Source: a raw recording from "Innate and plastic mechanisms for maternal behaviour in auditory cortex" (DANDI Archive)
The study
Mouse pups away from the nest emit ultrasonic distress calls, and virgin females can learn to retrieve them while co-housed with a mother and litter. The authors imaged calcium in excitatory or inhibitory auditory cortex neurons of female mice during pure tones, pup calls and tempo-morphed calls, to ask how much of the cortex's sensitivity to calls is innate and how experience and oxytocin shape it.

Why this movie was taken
It is one of many recordings, made to measure responses of excitatory neurons to pure tones in half-octave steps. Mouse EV62 (C57BL/6 female; the file's description also says NV62); pup experience is not described. In vivo two-photon imaging; a cell brightens as calcium rises with firing. Indicator not named. One grey panel; scale unrecorded, orientation possibly rotated or mirrored. Excerpt of raw frames 362-595 of 1450, 3.9 frames per second: 232 frames, 59.14 s. Sound times are not stored, so no change can be tied to a particular tone. Running mean of 3 frames (0.8 s), light smoothing, fixed contrast, gamma 0.7; no correction for motion or bleaching, so shifts of the tissue or focus may mimic brightness changes. The excerpt was not chosen for its content and may be uneventful.

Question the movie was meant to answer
Do excitatory neurons in the field change brightness while tones are played, and if so which cells, when and how strongly?

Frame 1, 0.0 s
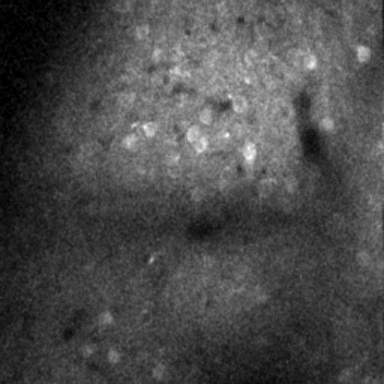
Excitatory neurons of a living mouse's auditory cortex, probably in the upper layers, fill this field, embedded in neuropil, the felt of their dendrites and axons. Sound-driven input from thalamus and other cortical cells depolarizes them; when they spike, voltage-gated channels admit calcium, the indicator brightens, and pumps and buffers then return calcium to rest over a second or so. Half-octave tones ask which cells prefer which frequencies. In rodent auditory cortex, neighbours often differ in tuning and many cells answer sparsely or unreliably, so a response should appear as a few cells brightening briefly rather than the whole sheet.

Here a loose cluster of somata stands out beside the darker band, several as rings around a dim nucleus, the pattern of an indicator kept out of the nucleus, while a few more cells lie scattered beyond the band. The band and the dark elongated gap are probably blood vessels or their shadows, since blood carries no indicator and absorbs light. A small bright spindle just past the band may be a piece of neurite. One frame cannot separate recent firing from strong expression or good focus, so the brightest cells, including one at the cluster's edge near the band, are not yet shown to be active.

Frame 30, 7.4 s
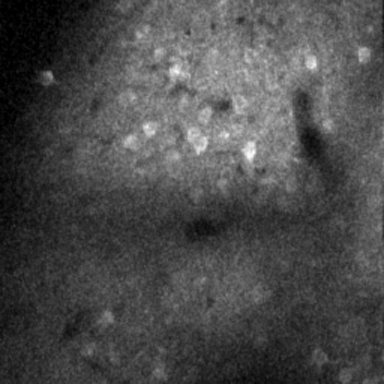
One excitatory neuron in the upper part of the cluster fired, probably in a burst. Its soma began to brighten by 2.6 s, peaked near 3.6 s with thin processes lit around it, then faded but was still raised at 7.4 s. Spikes spreading back into the dendrites probably opened calcium channels there too, and the thin processes emptied faster than the soma, as expected from their high surface-to-volume ratio. This fall outlasts the second or so I gave earlier; slow unbinding from the indicator or continued firing could explain it. Neighbouring somata kept their brightness, so a focus shift is unlikely.

At 7.4 s a second neuron, in the dark margin, stands out where none was visible at 6.1 s, a probable new onset. The spindle past the band had gone by 1.3 s, and another short segment beside the elongated vessel flared around 4.9 s: probably brief neurite activity. The bright cell near the band has stayed bright throughout, so it shows no clear response. Activity is sparse and staggered, and may be spontaneous rather than tone-driven.

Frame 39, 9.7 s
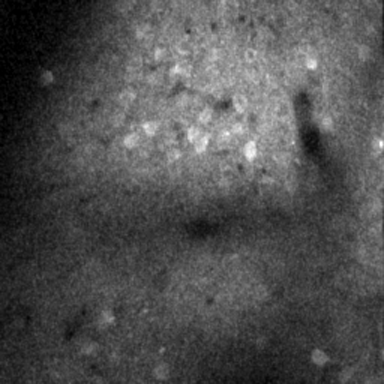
A neuron on the far side of the band, opposite the cluster, fired, probably in a burst. Its soma, a faint ring at 7.4 s, was bright by 7.7 s and brightest near 8.2 s, with a long thin process lit toward the field edge. Since fluorescence depends on calcium, the process probably existed already and became visible as spikes let calcium into it. It faded by 9.7 s while the soma stayed raised, repeating the slower somatic clearance seen in the first neuron.

As this cell decayed, a probable neuron at the edge beyond the elongated vessel brightened from about 8.7 s and remains bright. A neurite segment just past the band flared at 8.7–9.0 s, then faded. The dark-margin neuron and one near the upper corner dimmed, consistent with calcium clearance, though subtle changes in cell outlines suggest a small focus shift may contribute.

These staggered onsets do not resemble one synchronous response; tone-driven and spontaneous firing remain indistinguishable.

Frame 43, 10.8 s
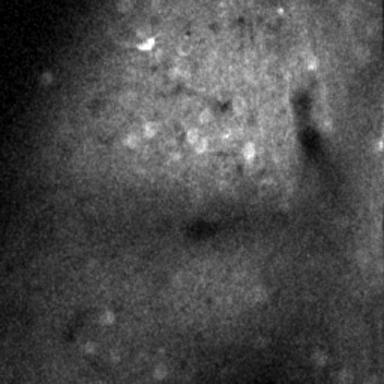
One structure at the upper margin of the cluster, probably an excitatory neuron's soma or thick proximal dendrite, lit up, consistent with a strong burst. It was faint at 10.0 s, clear at 10.2 s and the brightest object in the field by 10.5–10.8 s, with tapering processes on either side; the rise may be faster still, because the running mean blurs it. Spikes spreading into the dendrites would explain soma and processes lighting together.

The tissue also moved in depth here: one ring-shaped soma near the top of the cluster lost its outline by 10.2 s, the vessel's profile changed, and thin vertical streaks, possibly apical dendrites, emerged beside it. The shift could therefore have carried an already bright cell into focus. A small spot near the upper edge, new at 10.5 s, is equally ambiguous.

The far-side neuron has nearly faded, fitting calcium clearance after its burst, but defocus probably contributes. The bright cell near the band still shows no clear response.

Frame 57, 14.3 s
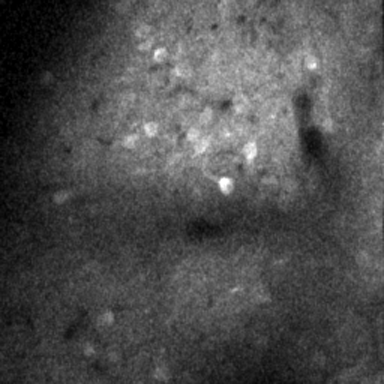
Separate excitatory neurons fired in succession, each probably in its own burst. A soma at the dim margin of the cluster, faint at 11.3 s, was bright by 12.0 s with a long thin process running toward the cluster; the process was fading by 12.5 s and the soma declined more slowly, again suggesting faster clearance in thin neurites. Short segments around the upper end of the elongated vessel lit in the same second, without an evident parent soma. By 13.8 s two more somata had brightened: one just below the upper-margin structure, already dimming at 14.3 s, and one beside the band that was still very bright, with a curved process lit.

The upper-margin structure stayed bright until about 12.0 s, then faded to a faint soma-like body while nearby somata kept their outlines. This strengthens a real calcium transient over the focus shift I raised earlier.

A small spot between two somata flared from 12.0 to 13.1 s without either clearly changing. It lies at the cluster end of the dim-margin neuron's process, so it may be a farther piece of that neurite or part of another cell. The sequence still suggests sparse firing, with no link to tones established.

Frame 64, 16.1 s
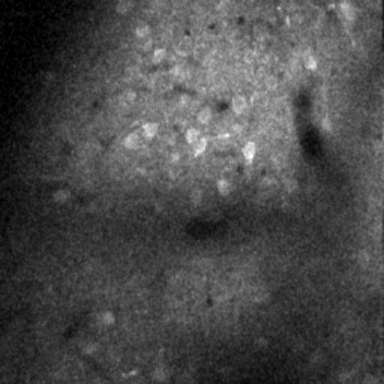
The neuron beside the band is clearing calcium after its burst. Its soma was still bright at 14.6 s but is a modest, paler body by 16.1 s, and its curved process was lost from view by 15.4 s, again ahead of the soma.

Meanwhile a neuron in the middle of the cluster probably fired: by 15.4 s its soma was brighter and a thin process lit beside it, reaching toward the bright cell near the band. The process then dimmed but remains visible at 16.1 s. The spot that flared near 12.5 s lies on the other side of this soma and stayed dark, so it was a separate event.

The tissue probably also shifted in depth around 15 s, because the whole field brightened briefly, a ring-shaped soma near the dark gap gained a crisp outline and other somata sharpened. Some of the central neuron's gain may therefore be focus. A soma-like body with a tapering process near the upper corner, clear by 15.9 s, is equally ambiguous. The persistently bright cell sharpened too, so this is no evidence that it fired.

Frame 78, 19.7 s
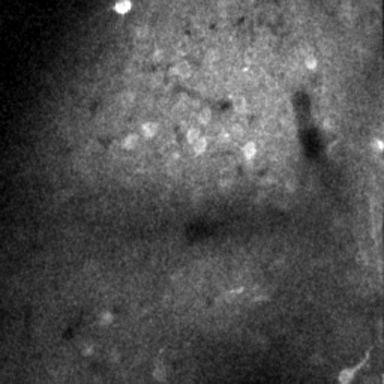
At least three excitatory neurons at the field's edges fired in staggered order, each probably in a burst. A soma beyond the elongated vessel lit by 17.9 s and stays bright; it sits where the edge neuron brightened near 9 s, so the same cell probably fired again, with long thin processes lit nearby. The lower-corner neuron's soma and tapering process emerged from 17.9 s and were clear by 18.4–19.2 s. A soma at the very edge above the cluster, barely visible at 16.1 s, rose sharply between 18.4 and 19.2 s with a thin process running toward the cluster. It is a different neuron from the upper-margin structure of 11 s, which lies farther in and stayed dark.

Neurites were active too. A segment past the band was lit by 16.6 s, peaked near 17.4 s and faded to thin strands; another beside the vessel was brightest at 17.9–18.4 s. Puncta near the upper edge flared at 17.4 s, possibly boutons or dendrites crossing the plane.

The neuron beside the band and the dim-margin neuron have nearly faded, consistent with calcium clearance. Most cluster somata changed little, so a focus shift alone is unlikely, but no link to tones is established.

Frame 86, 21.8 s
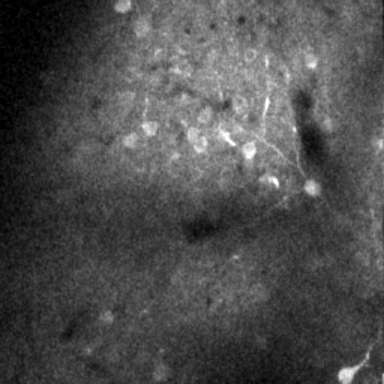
A neuron at the lower end of the elongated vessel probably fired a strong burst, with calcium raised throughout its dendritic tree. It was indistinct at 21.0 s, but by 21.5 s its soma and radiating dendrites were lit: one along the vessel, one reaching into the cluster and, more faintly, one toward the band.

Other neurites lit in the same half second: a thick segment beside the persistently bright cell, a vertical spindle and a curved piece near the band. They may belong to other neurons sharing an input, making this the most synchronous event so far, but a depth shift coincided with it. A ring-shaped soma and a pale upper soma emerged, and the vessel narrowed, so some structures may simply have entered the plane.

The lower-corner neuron brightened again by 21.5 s, possibly with further spikes. The upper-margin soma and the edge neuron dimmed, fitting calcium clearance with some defocus possible. A tone, spontaneous activity or movement-related arousal could all explain the event.

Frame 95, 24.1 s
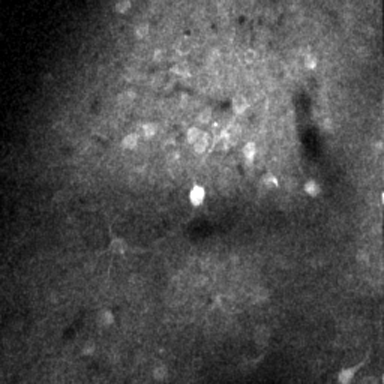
A neuron at the cluster's margin, above the band, fired what was probably a strong burst. Its soma was not visible at 23.0 s, faint at 23.3 s and the brightest object by 24.1 s. Somata nearby kept their outlines, favouring calcium entry over a focus shift. Frame averaging could stretch an abrupt onset into much of this ramp, so it need not mean accelerating firing. It lies far along the margin from the dim-margin neuron of 12 s, which stayed dark, so this is a different cell.

The vessel-end neuron peaked near 22.0–22.5 s, then cleared calcium. Its cluster-directed dendrite was largely lost by 23.0 s and the one along the vessel by about 23.6 s, while its soma remains raised. The thick segment and vertical spindle also faded gradually, which fits calcium decay better than the depth shift I raised earlier.

By 24.1 s another neuron appeared past the band, its soma pale and several dendrites faintly lit. An oblique beaded strand also lit within the cluster, pointing back toward the margin soma, so it may be that neuron's own dendrite, invaded by the same spikes. The lower-corner neuron dimmed.

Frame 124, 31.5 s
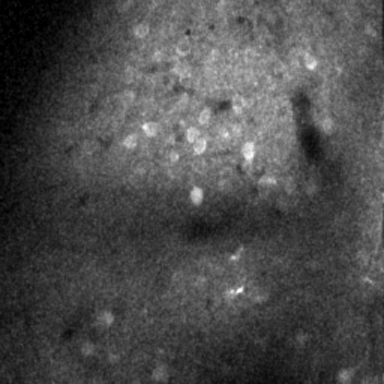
Excitatory neurons kept firing in staggered bursts, and the margin neuron fired again while still clearing its first load. Its soma dimmed until 27.1 s, then rose within a second to another peak near 28.2 s while neighbouring somata held steady, so renewed spikes explain the rise better than refocusing. This second burst, rather than slow clearance alone, probably keeps it raised at 31.5 s; the vessel-end neuron, which fired once, had largely faded by 27.6 s. The dendrites of the neuron past the band were almost gone by 25.3 s.

A soma just past the band lit by 25.3 s, then faded by 28.9 s. Between 25.6 and 26.6 s the curved body near the band, the thick segment and the vertical spindle brightened together, as they had at 21.5 s, but now without a new burst in the vessel-end neuron. They are therefore probably one other neuron's soma and dendrites. Its soma declined through 30.2 s, while most of the branches, including those beside the elongated vessel, had faded by 27.6 s. An upper-cluster soma lit near 28.4 s.

Two neurite segments past the band then became active in turn, by 28.9 and 30.2 s, and remain lit without an evident parent soma. Ring-shaped somata sharpened late, so focus may contribute to the fainter changes.

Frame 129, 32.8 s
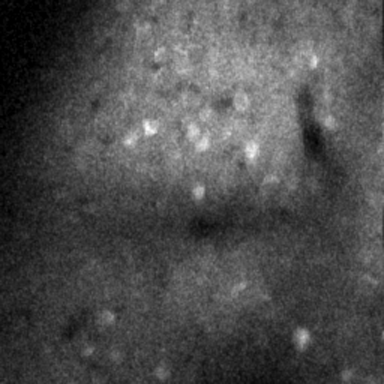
One excitatory neuron on the far side of the band, a little inward from the lower-corner neuron, probably fired a burst. Its soma was faint at 31.5 s, rose through 32.0 s and was one of the brightest bodies in the field by 32.3–32.8 s. The lower-corner neuron beside it stayed dim, so calcium entry explains this rise better than a general focus change, although no dendrites lit with it.

The two neurite segments past the band lost their calcium signal in the meantime: the one nearer the band was nearly gone by 32.5 s, and the brighter one fell to a pale strand by 32.8 s. Neither had shown a parent soma.

The tissue also shifted, probably in depth, most clearly at 32.8 s. Cluster somata blurred, an upper ring-shaped soma vanished and the one beside the dark gap looked larger and more filled. The margin neuron's further dimming and smaller profile may therefore mix calcium clearance with defocus. Firing remains sparse, with no link to tones established.

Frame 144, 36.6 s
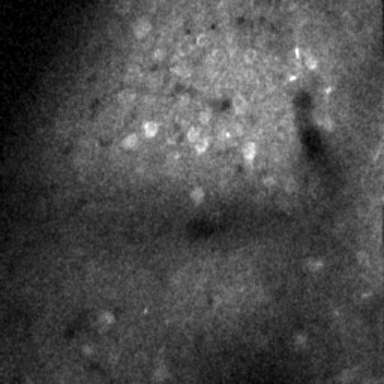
Two bursts are clearing while new activity shows mainly in neurites. The far-side neuron stayed bright to 33.3 s, had dimmed by 34.1 s and is only a pale body at 36.6 s, a decay of a few seconds that fits calcium unloading after a burst. The margin neuron is still dimming some 8 s after its second burst near 28 s; it regained a little brightness around 34–35 s as its outline cleared, so defocus had hidden some of its signal, but genuine calcium decline probably explains most of the loss since.

Thin strands beside the vessel side of the band and a short segment near the upper edge flared at 34.1 s and were gone by 34.8 s. By 36.6 s, three short segments lit around the upper end of the elongated vessel, all absent at 35.8 s. They lie where segments lit near 12 s, then together with the dim-margin neuron, which stayed dark this time. The neighbouring soma did not brighten either, so they may be dendrites of an out-of-plane neuron, or of several sharing input. A soma past the band also emerged faintly.

Ring-shaped and pale upper somata sharpened from about 34 s and persisted, suggesting refocusing rather than firing.

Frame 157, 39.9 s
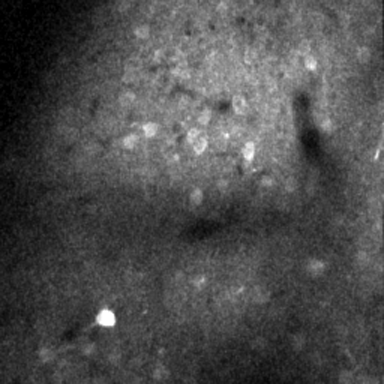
A neuron past the band, near the lower corner opposite the lower-corner neuron, fired in two steps. Call it the opposite-corner neuron: its soma has been faintly visible from the start, and it lies far from the cell that fired near 32 s, which stayed dim. Its soma rose by 37.6 s and partly faded by 38.9 s, then brightened sharply from 39.4 s to become the brightest body at 39.9 s, with a thin process faintly lit toward its corner. A few spikes followed by a stronger burst would explain this sequence. Its ring shape filled in at 39.9 s, but display saturation could cause that without calcium entering the nucleus. Cluster somata stayed nearly steady, so focus alone cannot explain the rise.

The three segments around the vessel's upper end dimmed by 37.1 s and were largely gone by 37.6 s, fitting rapid neurite calcium clearance. The soma past the band that emerged at 36.6 s peaked near 37.9 s. By 37.6 s a neurite at the edge beyond the vessel had lit; it is still raised at 39.9 s, suggesting continued or repeated activity. From 39.4 s the soma past the band that fired near 25 s brightened weakly; shared input with the bursting neuron is possible but unproven.

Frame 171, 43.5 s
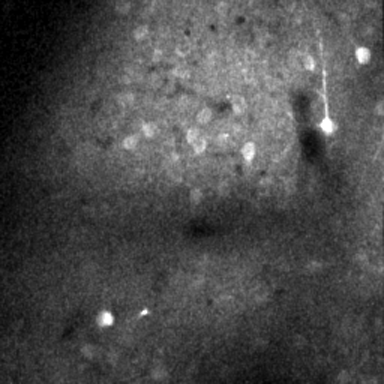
A neuron on the far side of the elongated vessel from the cluster fired what was probably a strong burst. Its soma and process were only faint at 43.0 s, but by 43.5 s the soma was brilliant and a long, straight process was lit with fine side branches. The process follows a faint streak already present at 39.9 s, so calcium revealed an existing neurite, probably an apical dendrite invaded by back-propagating spikes. Such a long in-plane stretch suggests that the imaging plane cuts obliquely through the cortex.

Earlier, a soma near the upper corner beyond the vessel rose sharply by 40.5 s and is still bright three seconds later, so it probably kept firing or took on a large calcium load. It is the corner cell that was already raised when the excerpt began. A second soma at the edge lit then too, but faded. The opposite-corner neuron is still close to the display's ceiling, which hides the start of its clearance, though its thin process is already lost; a short neurite segment near it lit by 41.7 s and persists. The edge neurite has faded. Cluster somata held nearly steady, which favours separate bursts over refocusing.

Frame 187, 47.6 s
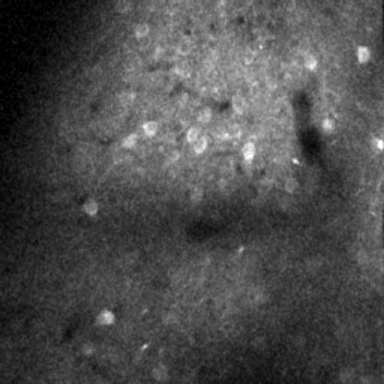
The bursting neuron beside the elongated vessel cleared its calcium while a new, nearly synchronous bout began. Its long process lost signal from 44.3 s and was barely visible by 46.3 s, ahead of the soma, now a pale ring. The ring's return suggests that display saturation or blur had hidden its nucleus at the peak. The opposite-corner and upper-corner somata are clearing much more slowly, suggesting larger loads or further spikes.

Two puncta near the upper edge flared from 44.8 s and largely faded by 46.9 s, without an evident parent soma, so they are probably neurites crossing the plane.

Between 46.9 and 47.6 s, a neuron in the dim margin brightened with a thin process toward the cluster. It lies nearer the band than the dim-margin neuron of 12 s, so it is a second cell there. The edge neuron beyond the vessel lit strongly at the same time, apparently for the third time after 9 and 18 s. The spot at the vessel's lower end and fine processes between the central cluster somata joined them, the same sites that flared together near 4.6 s, so these may be parts of one cell. A segment past the band lit too. Shared input, sound-driven or spontaneous, is possible, but cluster rings sharpened too, so refocusing may contribute.

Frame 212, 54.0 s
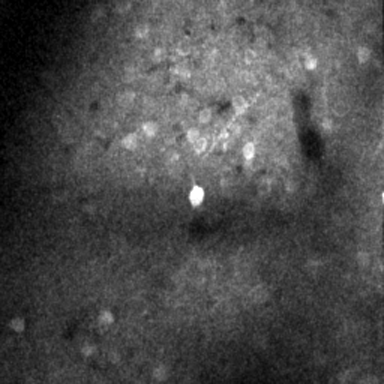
The margin neuron, just above the band, has fired another probable strong burst. Its soma was only a faint body through 53.0 s, but by 54.0 s it was brilliant, with a short process lit toward the cluster. Neighbouring somata barely changed, so calcium entry explains this better than refocusing. A beaded strand running obliquely through the cluster lit in the same second, where one had lit with this neuron at 24.1 s. It continues the line of the soma's short process beyond a narrow gap, so it is probably this neuron's own spiny dendrite, dipping briefly out of the plane.

Before that, the previous bout cleared. The second dim-margin cell, which fired at 47.6 s, was nearly gone by 52.0 s, as was the edge neuron, while the upper-corner soma returned to a pale ring. Neurite segments flared in turn, one across the vessel at 48.6 s and one past the band near 50.7 s; both had largely faded by 52.0 s. A soma at the field edge beyond the opposite-corner neuron lit by 53.0 s and is already dimmer. These staggered onsets continue the sparse firing pattern, still without a link to tones.

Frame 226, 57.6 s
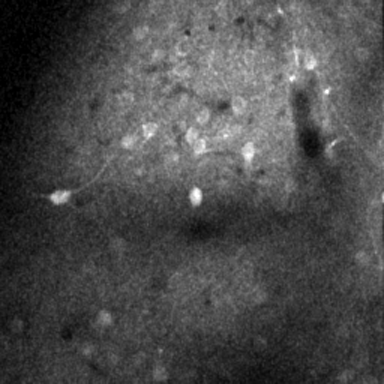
The dim-margin neuron that fired at 12 s is probably bursting again, as part of a loosely synchronous bout. Its soma was not evident at 56.3 s, clear by 57.1 s and brighter at 57.6 s, with its curved process lit toward the cluster. The three segments around the elongated vessel's upper end lit in the same second, as they had near 12 s with this neuron and at 36.6 s without it, along with strands lower on the vessel's far side and a process beside the central cluster somata. The repeat at the same sites makes chance coincidence or refocusing less likely and shared input plausible, although cluster rings sharpened too.

Earlier, a multipolar neuron just past the band lit its soma and several dendrites at 54.5 s, about half a second after the margin neuron's burst; its dendrites were lost by 55.8 s and its soma is almost gone. It is the cell that lit at 24.1 s, again just after the margin neuron, though two occurrences cannot establish coupling or common tuning.

The beaded strand, nearly continuous with the margin soma by 54.5 s, faded by 55.3 s, while that soma clears more slowly.

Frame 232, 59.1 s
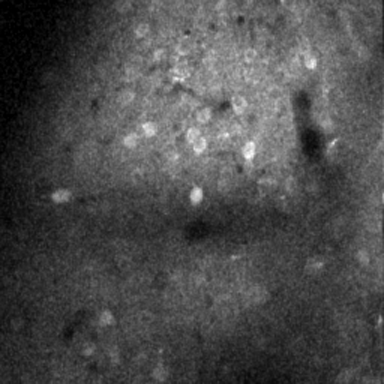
The dim-margin neuron and the neurites of the last bout are clearing calcium, while a few new sites light. The neuron's curved process was nearly lost by 58.1–58.4 s, ahead of its soma, which is still raised but pale. The segments around the vessel's upper end faded by 58.6 s while cluster rings stayed sharp, favouring a real transient over the refocusing I raised at 57.6 s. One strand beside the vessel's far side remains lit, and the margin neuron is again clearing slowly.

A short segment past the band lit by 58.1 s and persists. By 59.1 s an irregular bright patch had appeared beside an upper ring-shaped soma, probably neurites, and a soma-like body emerged past the band; both onsets are too late to follow. The persistently bright cell now shows a ring, probably from focus rather than firing.

Across the excerpt, excitatory neurons clearly changed brightness, sparsely and sometimes repeatedly, but without sound times none can be called tone-responsive.

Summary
Excitatory auditory cortex neurons integrate synaptic input; when they spike, voltage-gated channels admit calcium, which brightens the indicator until pumps and buffers restore rest. Here they fired sparsely, mostly in staggered, probable bursts, while many cluster somata changed little. An upper-cluster neuron peaked near 3.6 s and a far-side neuron near 8.2 s. Several cells fired repeatedly: the edge neuron (9, 18 and 47 s), the dim-margin neuron (12 and 57 s), a neuron with a curved body near the band (21.5 and 26 s) and the margin neuron (24, 28 and 54 s). Others fired once, such as the neuron beside the band (14 s) and a second dim-margin cell (47.6 s). At 43.5 s a neuron beside the elongated vessel lit together with its long, probably apical dendrite, consistent with back-propagating spikes. Processes usually lost calcium signal before somata, in about 1 s to half against nearly 3 s in two cells, as their high surface-to-volume ratio would predict. Looser bouts joined several sites near 21.5, 47.6 and 57 s. Depth shifts confounded fainter changes, most at 33 s, but steady neighbours support the strongest transients as real.

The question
The movie answers the question partly. Excitatory neurons clearly change brightness, but without sound times none can be called tone-responsive. The strongest changes are in the neuron beside the band (14.3 s), the edge soma above the cluster (19.5 s), the vessel-end neuron (22.5 s), the margin neuron (24.1, 28.2 and 54.0 s), the opposite-corner neuron (39.9 s), the upper-corner neuron (40.5 s) and the vessel-side neuron with its dendrite (43.5 s). These cells become among the brightest in the field, and several reach the display's ceiling, so their true peaks are hidden; the excerpt gives no spike count. The persistently bright cluster cell shows no clear response. Quiet cells need not be silent, since most single spikes escape detection in typical population imaging even with sensitive indicators (PMC8060029). Sparse activity is expected of this cortex: in awake rats, sounds typically drive high firing in under 5% of neurons at any instant (PMC2214813). Staggered timing allows differently tuned responses or spontaneous firing; stimulus-aligned, motion-corrected traces are needed.

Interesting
1. Calcium signals outlasted one another by very different amounts. Several bursts fell to half within about 1–3 s, whereas the upper-corner and opposite-corner somata took about 7 s. Renewed firing can cause this: the margin neuron's long signal after 24 s included a second rise at 28 s. Strong buffering by the indicator or weak extrusion, and clipping at the display's ceiling, could add to it. The difference is fairly certain; its cause is not. Simultaneous cell-attached recording would separate them.

2. Neurite segments flared without visible parent somata, for example past the band at 31.5 s. They could be dendrites or axons of out-of-plane neurons, or local dendritic events. Some probably belong to visible cells: the beaded strand in the cluster lit with the margin neuron at 24 and 54 s, in line with its process. The flares are fairly certain, the origin of most unknown. Fast volumetric imaging of sparsely labelled cells could trace them.

3. Some sites lit together more than once. The same multipolar neuron followed the margin neuron's bursts at 24 and 54 s, and segments at the vessel's upper end lit with the dim-margin neuron at 12 and 57 s, but alone at 36.6 s. Shared input, coupling, similar tuning or, for neurites, one parent cell are possible. The coincidences are fairly certain, their meaning is not, with two occurrences each. Longer recordings with and without tones, followed by paired recordings, would test this.

